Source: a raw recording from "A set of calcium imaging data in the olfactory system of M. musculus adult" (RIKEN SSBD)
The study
In vivo two-photon GCaMP imaging of the adult mouse olfactory system, from sensory neurons to mitral/tufted cells. The collection compares activity during nasal airflow (natural breathing, artificial sniffing or continuous flow) and during odors at several dilutions.

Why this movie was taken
It is one full-field trial of an odor series, in a living tracheotomized mouse. GCaMP3 reports calcium in olfactory bulb mitral/tufted cells (dendrites in glomeruli, inferred). The odor is eugenol 1:1000 (from the file name), with artificial sniffing at one cycle per 0.6 s (inferred). Both panels show the same 509 x 509 µm field. Left: fluorescence, gray. Right: dF/F against the 48-53 s mean; black no change, red to yellow to white increases, blue to cyan decreases. The 88 frames, 0.429 s apart, cover 39.9-77.3 s of an 81 s recording. Stimulus times are not recorded; onset near 55 s is only inferred from other trials. A 3-frame running mean blurs timing, sniffs are not resolved, flicker or banding may be aliasing, and motion and bleaching are uncorrected.

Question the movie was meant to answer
Does mitral/tufted calcium signal change around the odor period, and if so where, when and in which direction?

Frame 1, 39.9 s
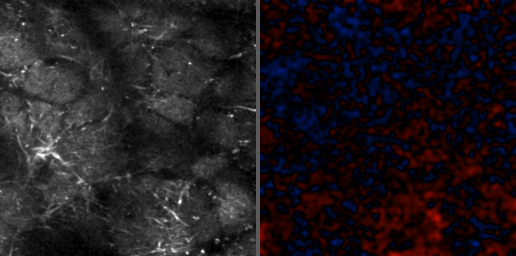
The glomerular layer of a living mouse olfactory bulb holds the apical dendrites of mitral and tufted cells, whose resting GCaMP3 fluorescence probably fills the rounded territories seen here. Most are roughly 40-120 µm across and separated by darker gaps; one territory crossed by bright dendrites spans about 190 µm, so it may hold more than one glomerulus. The brighter threads between and across the territories are probably dendrites or other processes, some converging on a small node.

From other work, each glomerulus collects axons from sensory neurons expressing one odorant receptor type, and those axons release glutamate onto the tufts. Depolarization opens calcium channels, so GCaMP3 brightens with excitation. Periglomerular and short-axon cells restrain this drive and can push calcium below its resting level. Airflow alone can also excite sensory neurons, so artificial sniffing may give the bulb a rhythmic tone before any odor arrives. Eugenol should therefore test which glomeruli gain calcium, which lose it, and which ignore it.

For now the network is at rest with respect to odor, well before the inferred onset. Differences from the later baseline are weak and patchy, and no glomerulus stands out as a filled, sharply bounded response. Calcium signal is slightly higher across one side of the field and lower toward the other; that broad gradient crosses glomerular borders, so slow drift, bleaching or sniff aliasing could explain it as well as neural activity.

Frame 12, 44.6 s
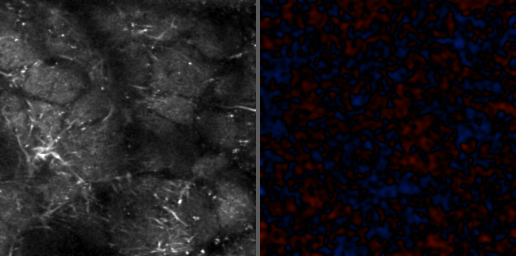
The mitral and tufted dendrites are still at their pre-odor baseline, with calcium hovering within a few percent of its resting level and no glomerulus holding a strong, sharply bounded response. The early gradient collapses within about a second: the large glomerular territory crossed by bright dendrites goes from slightly above baseline to slightly below, returns near or just above it at about 42.9 s, then dips again. A smaller territory near the field's edge stays weakly raised for about two seconds and is mildly low by 44.6 s, and a territory beside the convergence node waxes and wanes between about 1 and 8% above baseline. These swings are faint and mostly reversible, so they are not odor events.

Such quick reversals weaken my earlier suggestion of slow drift or bleaching. More likely is sniff-driven or spontaneous calcium fluctuation, sampled at different phases as the scan crosses the field. Tissue movement can contribute little, because the field stays steady to within about 0.2 µm. Resting fluorescence and dendritic layout look unchanged, so a later response must outlast or exceed this background to count.

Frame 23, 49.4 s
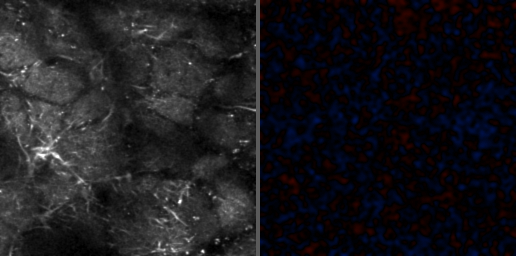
The mitral and tufted dendrites are still at their pre-odor baseline, and no glomerulus makes a sustained response of its own. Calcium signal varies weakly in zones that look broad: at 46.8 s one half of the field is slightly raised while the opposite half, including the large territory crossed by bright dendrites, is slightly low. By 47.6 s part of that territory is back above baseline, and by 48.5 s the slight rise lies mainly across the middle glomeruli, one of which had dipped by about 4% at 47.2 s.

The fluctuation is not indifferent to glomeruli, however. Since the start, the large territory, a small round glomerulus beside it, a peripheral neighbour and an edge territory have rippled by about 2% every 1.5 s, while other glomeruli hardly have. Sniffs at 0.6 s, sampled every 0.43 s, would appear at just that period. Airflow is therefore probably driving some glomeruli more than others, with the scan catching them at different sniff phases. From other work, airflow excites sensory axons in only about half of glomeruli (PMC13116878). The flatter map at 49.4 s need not mean the network has quieted, because this moment falls inside the reference window. Resting fluorescence and dendritic layout are unchanged, leaving a stable background for judging eugenol.

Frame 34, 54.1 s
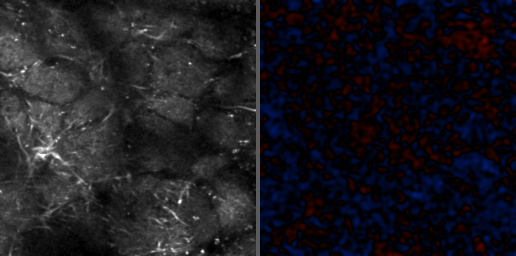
Mitral and tufted dendrites remain near their pre-odor resting calcium, but some fluctuations are now more local than the broad zones described earlier. A fine branched process, probably a dendrite, gains about 14% at 50.6 s, then falls to about 13% below baseline by 53.2 s. A brief spontaneous calcium transient fits best, because rise and fall occur in the same place and the field stays steady to about 0.2 µm; since the transient lies inside the reference window, it also raises the mean and exaggerates the later dip.

The small round glomerulus is weakly raised at 50.2 s and low at 54.1 s, while another at the edge rises only around 51.1 s. The first belongs to the set of glomeruli that keep rippling at the 1.5 s period expected of undersampled sniffs, so airflow input probably shapes it. The edge glomerulus carries little of that rhythm, so spontaneous input or local inhibition is likelier there.

At 54.1 s, one peripheral patch is slightly high and several territories on the opposite side are slightly low. These changes are no larger than earlier swings, so they show neither eugenol excitation nor suppression yet.

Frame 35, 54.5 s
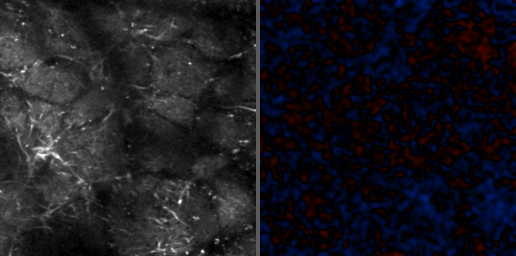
Mitral and tufted dendrites are still close to resting calcium just before the inferred odor onset, and no glomerulus has clearly started to respond to eugenol. A peripheral glomerulus and part of the neighbouring large territory crossed by bright dendrites are slightly further below baseline than at 54.1 s, while a small territory beside them has drifted back toward baseline. The weakly raised patch on the opposite side persists, reaching a little closer to the field's edge.

The lowered glomeruli could be receiving slightly more local inhibition or less airflow-driven input, but the dips are no deeper than earlier swings, and sniff phase could produce them too. Their persistence is weak evidence, because the running mean makes neighbouring frames share data. Resting fluorescence and dendritic layout are unchanged. If this is the beginning of odor suppression, the dip should deepen and fill those glomeruli to their borders; a background fluctuation should reverse within a second or two.

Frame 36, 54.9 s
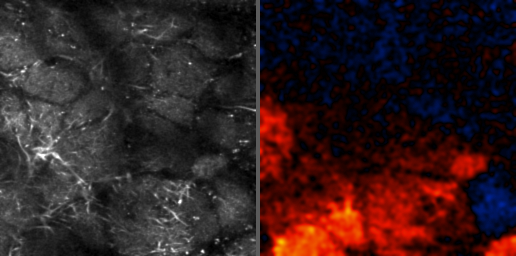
Eugenol has probably reached the nose: within one frame, mitral and tufted dendrites gain calcium across roughly half the field, far beyond any earlier swing. The large dendrite-crossed territory, the small round glomerulus beside it and territories along the edge rise as units, as expected if receptor-matched sensory axons are exciting their tufts. The strongest relative rise is in two adjoining territories, one of which was dim at rest, which inflates dF/F. Weaker signal between glomeruli may come from other processes or out-of-focus tissue.

The peripheral glomerulus that was already slightly low now falls further below baseline, nearly to its borders, while its neighbours rise. Lateral inhibition through periglomerular or short-axon cells could do this, but so could a loss of the airflow-driven input that made this glomerulus ripple before. In other work, calcium suppression in these dendrites was nearly always matched by suppressed glutamate input (PMC8059884). The large territory's earlier dip reversed, so it was background.

The other half stays near or slightly below baseline, but it may have been scanned before the odor arrived, so its silence is not yet evidence of selectivity. The running mean probably also dilutes this first rise.

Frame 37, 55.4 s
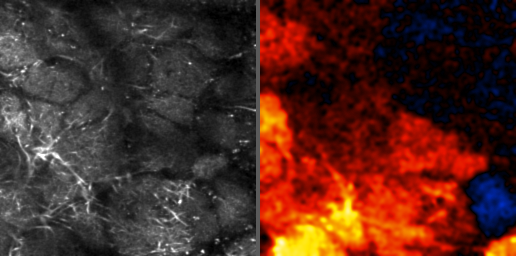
Eugenol's excitation is strengthening and spreading to more mitral and tufted tufts. The two strongest adjoining territories climb further, though the running mean probably stretches a faster rise. A dim territory beside the small round glomerulus now joins in, as does a glomerulus at the far edge of the previously quiet half. Late scanning therefore probably explains part of that earlier silence.

Selectivity is now clearer: the well-outlined oval glomerulus between two responding edge territories stays near baseline, and much of the opposite corner remains flat or slightly low. Their receptors may bind eugenol weakly, or inhibition may cancel their input.

A bright process running from the strongest territory toward the convergence node also gains calcium, so the signal includes an identifiable process, probably a dendrite carrying depolarization or spikes. The node itself rises much less.

The suppressed glomerulus now dips throughout, with sharp borders against active neighbours, meeting the test for odor suppression if the dip lasts. Its cause stays open between local inhibition and reduced sensory or airflow drive.

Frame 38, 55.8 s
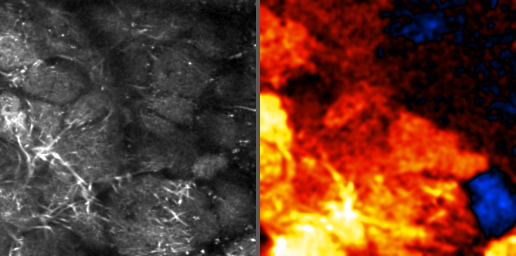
Eugenol is now recruiting additional mitral and tufted tufts while those already excited gain more calcium. The edge glomerulus beside the convergence node rises steeply enough to brighten in raw fluorescence, nearly matching the two strongest territories, and the processes running from it also climb. A three-frame mean would turn an abrupt step into a ramp like this, so the gradual build-up need not be physiological.

The small elongated territory in the middle of the field is different: it was barely distinct from its surroundings at 55.4 s and now stands out, strongest along its margin. Its later appearance suggests a longer latency, perhaps because weaker receptor drive needs another sniff to accumulate.

The oval glomerulus nearby still rises little, supporting selectivity. In the opposite corner, the scattered shallow dips shrink, but one patch contracts into a compact dip that is slowly deepening, so a second suppressed site may be forming there. The suppressed glomerulus dips further, to about 16% below baseline, and keeps its sharp borders, which makes background fluctuation unlikely without saying whether inhibition or lost drive is responsible.

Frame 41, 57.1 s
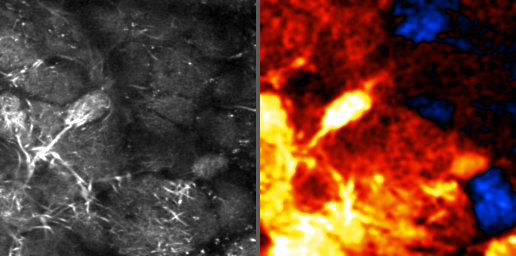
Eugenol's response is now diverging: one late glomerulus ignites while several early ones fade. Mitral and tufted tufts in the small elongated glomerulus gain calcium steeply until 56.7 s, then more slowly to 57.1 s, rivalling the strongest territories and brightening clearly in raw fluorescence. It reaches half its rise about 0.7 s after the edge territory at the same scan level, roughly one sniff later, so scan order cannot explain the delay. Weaker or slower receptor drive, recurrent excitation or release from inhibition could. The process joining it to the convergence node brightens too, probably a dendrite carrying depolarization or spikes from the tuft.

Meanwhile, the dim territory beside the small round glomerulus, the far-edge glomerulus and a territory below the node lose part of their rise. The small round glomerulus holds its signal, and the strongest territories stay high, so odor loss alone is unlikely; adaptation or growing local inhibition could be trimming weaker inputs.

The distant edge patch sinks to about 12% below baseline and a smaller dip emerges mid-field, so the opposite corner now holds suppression rather than mere background. The sharply bordered suppressed glomerulus stays low.

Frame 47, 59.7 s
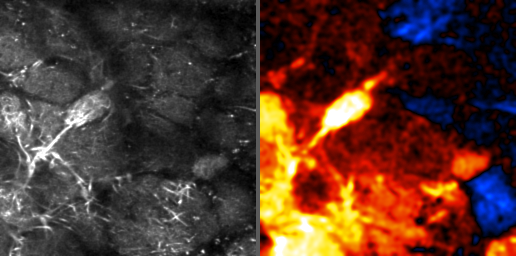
Eugenol's response is narrowing to its strongest glomeruli, while weaker excitation fades and suppression spreads. Mitral and tufted tufts in the elongated glomerulus and along the strongest edge territories keep most of their calcium gain about four seconds after onset. The diffuse rise beyond them, in contrast, sinks toward baseline, mostly by 58.4 s, and the large dendrite-crossed territory and the small round glomerulus lose signal more gradually. Receptor adaptation or growing local inhibition would trim weak inputs this way.

A short process at the outer pole of the elongated glomerulus keeps gaining calcium until about 58.8 s, after the tuft levels off. It may be another dendrite or a juxtaglomerular cell recruited late, and its gain argues against bleaching alone.

The sharply bordered glomerulus stays suppressed, near 19% below baseline. The distant edge patch and mid-field dip widen, and a thin process, probably a dendrite, near the field's edge falls below baseline. Sustained inhibition or reduced glutamate drive would each fit, though drift could contribute to the shallowest dips.

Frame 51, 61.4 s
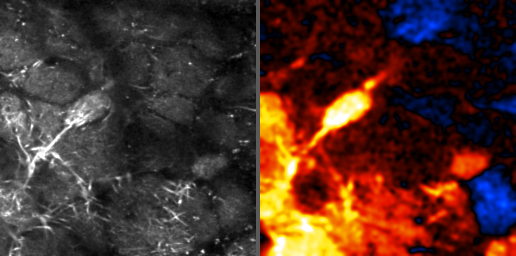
Eugenol's response is now declining slowly, though not equally, without changing its pattern. Mitral and tufted tufts in the elongated glomerulus lose about a tenth of their calcium gain, while the strongest edge territories lose about a tenth to a quarter and still stay high. The large dendrite-crossed territory and the small round glomerulus fade gradually. The weakly excited territory between them and the elongated glomerulus sinks almost to baseline, with tiny patches just below it. Within the large territory, a few bright dendrites hold more signal than the neuropil around them, perhaps because their cells receive stronger drive or clear calcium more slowly.

GCaMP3 usually decays within about a second once activity stops, so this gentle decline probably means that odor drive persists and is adapting.

The sharply bordered glomerulus stays fully suppressed, and the thin process near the edge remains low, but the mid-field dip becomes shallower and breaks up. Suppression is therefore no longer spreading as I described at 59.7 s, which favors adapting sensory input over steadily growing inhibition as the cause of the fading, though local inhibition could still contribute.

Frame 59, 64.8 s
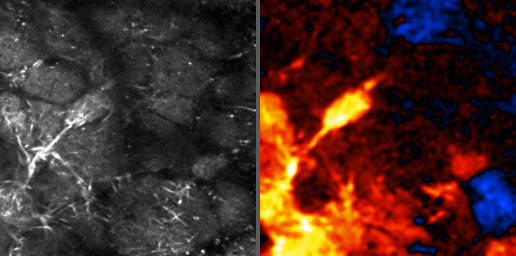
Eugenol is still driving its preferred glomeruli almost ten seconds after onset, but excitation is relaxing slowly toward baseline. Mitral and tufted tufts in the elongated glomerulus lose about another quarter of their gain, and the strongest edge territories somewhat less. The small round glomerulus fades proportionally more, while bright dendrites in the large territory still exceed their surrounding neuropil. No sudden fall marks odor offset, so adapting receptor drive remains the simplest explanation.

The mid-field dip breaks into scattered specks by about 62.7-63.5 s, and the thin process near the edge becomes only somewhat less low. Bleaching cannot explain the mid-field recovery. The sharply bordered glomerulus holds a flat dip of 17-20%, and the 1.5 s sniff ripple it carried before the odor has vanished, while excited neighbours such as the small round glomerulus ripple more strongly than before. Airflow in the nose therefore continues, but it no longer reaches these dendrites as calcium, because either their sensory drive or their response to it is blocked. The distant edge patch also stays low with a weaker ripple. Tiny low spots beside the large territory's dendrites are unlikely to be movement, since the field is steady to about 0.2 µm, but they are too small to call inhibited cells.

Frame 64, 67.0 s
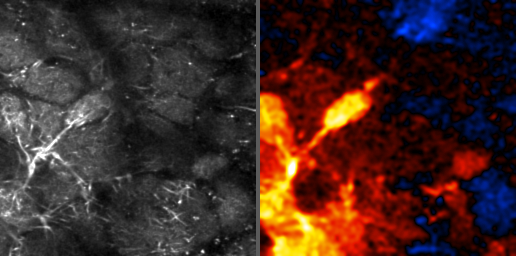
Eugenol's effect may be starting to end: after about two seconds of little change, suppression and moderate excitation weaken together in the last frame. The sharply bordered suppressed glomerulus holds its dip through 66.6 s, then regains calcium and loses its crisp edge by 67.0 s. The small round glomerulus, steady or slightly raised until then, and the large dendrite-crossed territory both lose signal at the same moment. Opposite changes moving toward baseline together suggest falling odor drive, with inhibition of the suppressed glomerulus easing too, rather than bleaching or a global drop.

These glomeruli lie in the half that showed odor onset first, so late scanning could again explain why the distant edge patch stays low. The elongated glomerulus and strongest edge territories remain high, perhaps because their calcium clears more slowly or their input persists. A shallow new dip near the small round glomerulus, from about 66.1 s, could be background. A real offset should soon lower the strong tufts too.

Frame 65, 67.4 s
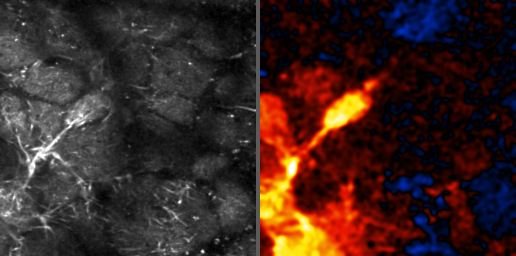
Eugenol drive now appears to be ending, because the decline has reached a strong responder. Mitral and tufted tufts in the edge territory beside the elongated glomerulus lose much of their calcium gain within one frame, while the elongated glomerulus and the territories around and below the convergence node stay high. Clearance may be slower there, or their higher calcium may keep GCaMP3 near saturation. The small round glomerulus falls almost to baseline and the large dendrite-crossed territory fades further.

Inhibition or lost drive is easing too: the sharply bordered glomerulus recovers further, and the distant edge patch becomes shallower one frame later, as late scanning predicted.

The well-outlined oval glomerulus beyond the strong edge tufts, which had crept up to about 10% during the odor, instead gains calcium as a unit to about 18%, possibly an off response or release from inhibition. Meanwhile, a new dip opens along the large territory's upper margin, from baseline to about 7% below it, so this excited territory may be entering a post-odor undershoot. The oval's gain and this dip both need to persist to count.

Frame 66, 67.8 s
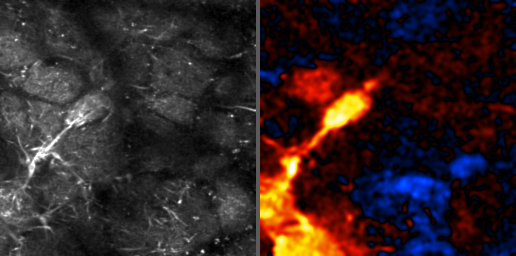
Eugenol drive has probably stopped for much of the field, and some excited mitral and tufted tufts have overshot into a post-odor trough. The small round glomerulus swings to about 15% below baseline as a unit, and the dip across the upper part of the large dendrite-crossed territory deepens and widens. This strengthens the undershoot reading: fatigued sensory neurons may carry less airflow drive, or inhibition may outlast the odor.

The edge territory beside the elongated glomerulus falls almost to baseline, with small parts slightly negative, while a thin process from it to the convergence node stays raised. A branched process farther below the node loses most of its signal. The running mean could spread one abrupt drop over these last three frames.

The elongated glomerulus, node and strongest territories barely change, so input or calcium outlasts the drop there. The sharply bordered glomerulus has returned to or just above baseline, confirming relief from suppression, and the thin process near the field's edge and the mid-field dip swing to about 7% above it. The oval glomerulus keeps its gain with crisper borders, favouring an off response or disinhibition.

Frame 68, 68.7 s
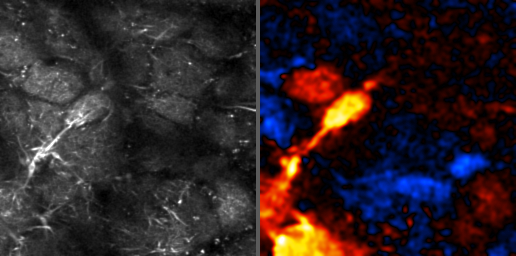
Eugenol drive is now failing in one of the strongest responders too, so the active map is shrinking toward the elongated glomerulus, the convergence node and the strong territory farther below it. Mitral and tufted tufts in the edge territory just below the node lose calcium steadily across the interval, perhaps because their stronger input or slower clearance delayed the fall.

The edge territory beside the elongated glomerulus crosses from baseline into a clear trough, and its thin process to the node fades with it. A formerly excited branched process below the node also turns slightly negative as the neighbouring dip spreads. The undershoot therefore follows strong as well as moderate excitation, fitting fatigued airflow drive or lingering inhibition.

The suppressed sites rebound together: the formerly suppressed, sharply bordered glomerulus now sits about 11% above baseline across most of its area, the thin process near the field's edge and the mid-field dip each peak at about 11-12% above baseline at 68.2 s, and the distant edge patch climbs back to baseline. Shared overshoot fits excitability or sensory input returning once the odor leaves. The oval glomerulus keeps its gain, now for over a second, strengthening the off-response or disinhibition reading.

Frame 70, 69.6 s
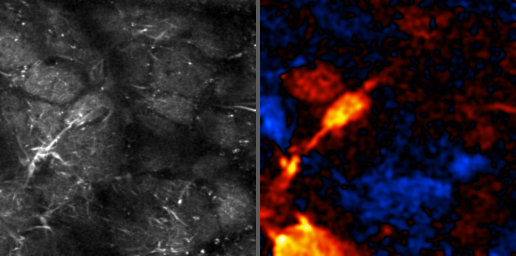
Eugenol's last excitation is now decaying everywhere, including in the elongated glomerulus, which ignited late and has been among the last to fade. Its mitral and tufted tufts lose about a third of their calcium gain across both frames, together with the process toward the convergence node and the node itself, which falls at least as fast. The strong territory farthest below falls more slowly, losing about a fifth. The territory just below the node keeps sinking toward baseline. A staggered decline about two seconds after the first losses fits slower calcium clearance or GCaMP3 near saturation, although lingering input could also contribute.

The after-effects are relaxing too. The small round glomerulus and the large dendrite-crossed territory climb partway out of their troughs, the latter's becoming shallower and more diffuse, and the sharply bordered glomerulus loses most of its small rebound. The oval glomerulus also dims slightly, suggesting a transient off response or disinhibition. The edge territory beside the elongated glomerulus stays in its trough, perhaps because it fell later. The distant edge patch, suppressed during the odor, now rises to about 7% above baseline, a weak, later rebound like that of the other suppressed sites.

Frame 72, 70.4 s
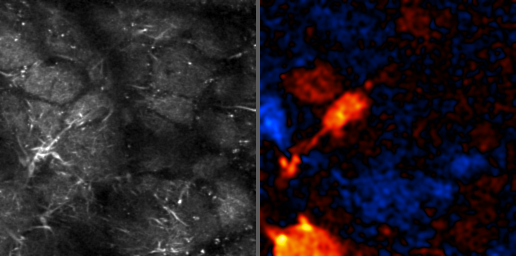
Eugenol's residual excitation keeps draining from the elongated glomerulus and its partners. Mitral and tufted tufts in the elongated glomerulus lose calcium at a steady pace in both frames, and the process toward the convergence node and the one at its outer pole thin out with it. The node falls too, and the territory just below it reaches baseline without yet dipping clearly below.

The strong territory farthest below the node also declines, by about a fifth across these frames, only somewhat more slowly than the elongated glomerulus. About three seconds after the first losses, that is long for GCaMP3 decay alone, so slow calcium clearance or lingering input, perhaps from odorant held in the nasal mucus or from recurrent excitation, may prolong it.

The small round glomerulus recovers a little more from its trough, while the large dendrite-crossed territory and the edge territory beside the elongated glomerulus stay low. The oval glomerulus dims slowly. Faint dips spreading across the middle and far side ignore glomerular borders, so background or drift could explain them.

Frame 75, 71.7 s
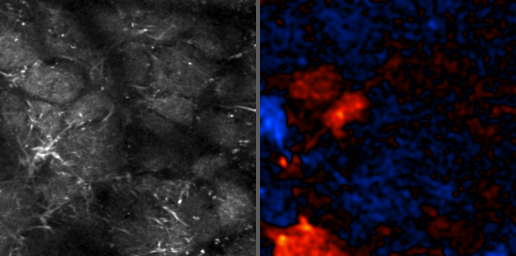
Eugenol's after-effects are fading from both directions: the remaining excitation drains while the earliest troughs refill. Mitral and tufted tufts in the elongated glomerulus lose calcium steadily, as does the process toward the convergence node. The node dims unevenly, leaving one small spot high, perhaps a single process or cell that clears calcium slowly. The strong territory farthest below keeps declining, by more than two fifths across the interval; slow clearance or waning input could both explain its lag.

The small round glomerulus returns almost to baseline about four seconds after its trough began, and the large dendrite-crossed territory's dip becomes shallow and patchy. These upward recoveries argue against bleaching and fit fatigued airflow drive recovering or inhibition wearing off. The edge territory beside the elongated glomerulus, which fell later, remains in its trough. The territory just below the node now slips weakly below baseline, probably a late undershoot, though drift could contribute. The oval glomerulus holds a modest gain.

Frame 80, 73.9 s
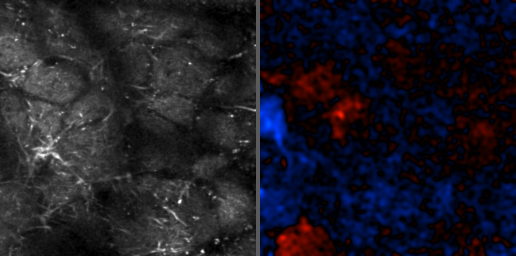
Eugenol's remaining excitation is nearly spent, while inhibition or fatigue still holds some formerly excited tufts below baseline. Mitral and tufted tufts in the elongated glomerulus lose calcium until about 73.0 s, then level off with a weak residue in a small core and one short branch. The process toward the convergence node drops out by 72.6 s, and the node's last high spot fades to a trace by 73.9 s, as expected of a slowly clearing process or cell. The strong territory farthest below keeps declining smoothly.

The edge territory beside the elongated glomerulus stays about 19% below baseline with no recovery more than five seconds into its trough, and the thin process toward the node joins the dip. Its later fall alone, as I suggested before, therefore no longer explains the delay. Stronger prior excitation does not explain it either, because the equally excited adjoining territories and the elongated glomerulus have shown little or no trough. The edge territory differs in having carried an airflow ripple before the odor, so it had tonic drive to lose to sensory fatigue or inhibition. The broad shallow dip below the node also spreads slightly, but drift could contribute. The oval glomerulus loses its crisp outline as its gain weakens, fitting a transient off response or disinhibition.

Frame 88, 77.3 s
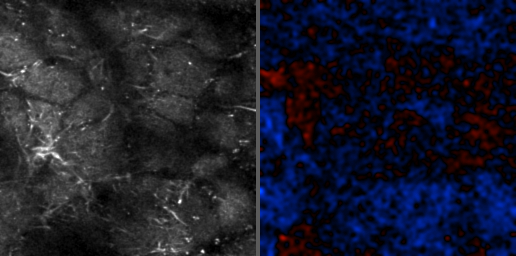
Eugenol's specific response is nearly over, and the mitral and tufted dendrites are settling back into background fluctuation. The elongated glomerulus loses its last weak calcium gain by about 75.6 s, and the strong territory farthest below the convergence node shrinks to scattered patches and one small spot.

The edge territory beside the elongated glomerulus holds most of its trough through 75.6 s, then regains calcium, from about 19% to 11% below baseline by 77.3 s, while the thin process toward the node only begins to recover. A rise after roughly eight seconds fits fatigue or inhibition wearing off, and argues against bleaching as the trough's main cause. The territory's airflow ripple has not returned, so its tonic drive is probably still reduced.

The small round glomerulus flickers on its own, rising to about 7% at 76.0 s and fading by 76.9 s, as it did near 73.0 and 74.5 s. That 1.5 s spacing is what undersampled 0.6 s sniffs would give, so airflow is probably driving it again. The shallow dip that strengthens across the lower field at 77.3 s crosses glomerular borders with a straight, band-like edge, so sniff aliasing is likelier than renewed inhibition. Its early form below the node, which I tied partly to undershoot, may have been the same background. The oval glomerulus keeps only a patchy remnant.

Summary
Each glomerulus collects input from sensory neurons expressing one receptor type, and GCaMP3 reports how that input, shaped by local circuits, changes calcium in mitral/tufted dendrites. From 39.9 to 54.5 s the tufts fluctuated by a few percent; some glomeruli rippled every 1.5 s, as expected of undersampled 0.6 s sniffs. At 54.9 s excitation appeared in about half the field, while one sharply bordered glomerulus fell below baseline. By 55.8-57.1 s the elongated glomerulus joined strongly, about one sniff late. Diffuse excitation then faded, and by 61.4 s strong glomeruli and their processes stood out beside suppressed territories. The response declined slowly, probably through adaptation, until about 67 s, when excitation and suppression relaxed together, probably because odor drive was ending. By 68.7 s, several excited territories were below baseline, an oval glomerulus had newly risen, and the suppressed sites were rebounding. The elongated glomerulus lost its gain only by about 75.6 s. At 77.3 s mostly background remained, although the edge territory's recovery from its trough was still incomplete.

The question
Yes: mitral/tufted calcium changes in both directions, and the sharp glomerular borders argue against a global artifact. Two other eugenol trials of the same field repeat the map, the late elongated glomerulus, the troughs and the oval's rise at nearly the same times, so these are odor-period responses rather than chance. Excitation (54.9-61.4 s) is strongest in the edge territories, the elongated glomerulus and their processes. Suppression fills one sharply bordered glomerulus, by 17-20%, and, less crisply, a distant edge patch. Relaxation from about 67 s and opposite after-effects suggest odor offset after about 12 s. Without recorded stimulus times or an air-only trial, I cannot prove that eugenol itself caused every change. Scan order and the running mean limit latencies, and shallow dips such as the broad one at 77.3 s remain ambiguous.

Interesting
1. The oval glomerulus crept up to only about 10% during the odor, then jumped to about 25% from 67.4 s and faded over several seconds. This could be an off response, known in bulbar juxtaglomerular neurons (PMC3578271), or release from inhibition. I am confident of the rise, which all three trials show, but not of its cause. Varied odor duration and local GABA-receptor block would test it.

2. The suppressed glomerulus carried the sniff ripple before the odor, lost it during the dip while excited neighbours rippled more, and regained it afterwards. Airflow therefore continued but stopped driving these dendrites. Reduced glutamate input, which usually accompanies such suppression (PMC8059884), or inhibition could do this; confidence in the loss is high, in the mechanism low. Imaging glutamate or sensory axons there would decide.

3. After the odor, the small round and edge glomeruli undershot by about 20%, but the equally or more strongly excited elongated glomerulus did not. Across excited tissue, trough depth followed the pre-odor sniff ripple, not peak excitation, in all three trials. Undershoot is probably lost airflow drive, through sensory fatigue or lingering inhibition. The first glomerulus recovered in about four seconds, the second not fully by 77.3 s. Imaging sensory axons with and without airflow would separate the causes.

